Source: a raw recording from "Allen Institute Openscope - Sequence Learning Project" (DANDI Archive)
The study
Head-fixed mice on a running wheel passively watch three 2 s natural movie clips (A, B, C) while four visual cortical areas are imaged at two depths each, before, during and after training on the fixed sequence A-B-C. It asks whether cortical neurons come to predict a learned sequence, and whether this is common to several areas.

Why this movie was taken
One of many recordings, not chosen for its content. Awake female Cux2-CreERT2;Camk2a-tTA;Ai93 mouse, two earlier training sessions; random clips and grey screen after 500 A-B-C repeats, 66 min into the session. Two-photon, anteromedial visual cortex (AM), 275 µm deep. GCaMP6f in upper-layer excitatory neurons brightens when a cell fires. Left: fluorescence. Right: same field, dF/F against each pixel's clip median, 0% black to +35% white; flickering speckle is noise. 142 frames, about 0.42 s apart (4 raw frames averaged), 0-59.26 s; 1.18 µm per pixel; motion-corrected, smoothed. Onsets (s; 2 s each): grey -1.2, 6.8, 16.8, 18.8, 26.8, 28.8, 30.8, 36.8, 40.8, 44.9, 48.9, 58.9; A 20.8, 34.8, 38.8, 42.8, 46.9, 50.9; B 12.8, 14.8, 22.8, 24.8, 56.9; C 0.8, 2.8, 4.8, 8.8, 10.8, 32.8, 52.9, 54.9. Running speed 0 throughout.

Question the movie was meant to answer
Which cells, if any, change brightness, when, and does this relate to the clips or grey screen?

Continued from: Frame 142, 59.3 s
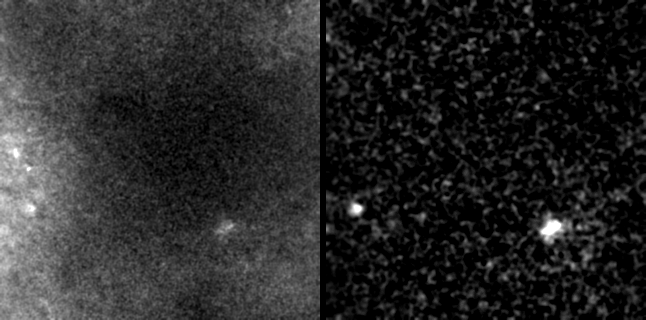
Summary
In AM, excitatory neurons spike, calcium enters, and GCaMP6f brightens until that calcium is cleared. Over this minute in a stationary mouse, most cells stay quiet and a few fire brief, scattered bursts in every clip and in grey. The most active neuron, right of and below centre, bursts in the third C (5.9 s), again at 10.5 s and from 11.8 s through the fifth C, stays raised into B (13.9 s), fires late in the second B (16.4 s), weakly in grey (27.7 s), and again from 58.4 s to the end. After the third C it fades over about 2 s. Some weaker cells follow a clip. A central cell rises in A at 21.9, 35.3, 43.7 and 47.9 s, and a structure left of and below it in several of the same clips. A left-edge spot fires in C at 3.8, 5.9, 9.7 and 34.0 s, and an upper-right patch in C at 9.2 and 33.6 s. The bright left-margin neuron fires in grey (38.2, 46.7 s) and late in A. The tissue hardly moves (under 0.4 µm sideways) and stays equally sharp, so focus shifts explain little.

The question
Yes, in part. The strongest bursts follow no clip: the burst-prone neuron fires in C, B and grey, and its calcium is still rising 0.4 s into grey. But the central cell rises 0.5 to 1.1 s into at least four of six A clips and never clearly in B, C or grey; shuffling the clip labels rarely matches this (p below 0.001), and a field-wide test also finds A-preferring sites (p below 0.01). It is silent at C clips that follow grey, so image onset alone does not drive it. The left-edge spot fires around the middle of C in four of eight clips (p below 0.001). These responses vary in size and skip repeats. In primary visual cortex, too, movie responses are sparse and well timed but stochastic from spike to spike (PMC8397750). No cell reliably marks grey. Running cannot explain any event; sequence prediction is untested.

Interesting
1. One neuron bursts repeatedly between about 6 and 17 s, weakly at 28 s, and again from 58 s. Slow swings in excitability or arousal could gate it. I am confident of its identity, because the soma and its lit processes coincide, but not of the cause. Longer recordings with pupil tracking would test this, against chance clustering and C/B content.

2. Two A-preferring sites are active near the same phase of A. In two other one-minute recordings of this mouse, six days earlier and four days later, the left one's site again averages brighter in A than in other stimuli, carried by a few events; the central cell's does not. A lasting but unreliable movie response is plausible; confidence is moderate. Many A repeats would decide.

3. An upper-right patch about 80 to 100 µm across brightens early in two C clips, with compact cells within it or following it. Shared input to local neuropil may recruit these cells. Confidence is low to moderate, with two events in eight clips. Volumetric imaging plus axonal imaging of inputs could test it. The diffuse rise around the burst-prone neuron at 58.4 s is different: it retraces that cell's own processes, so it is probably dendritic.

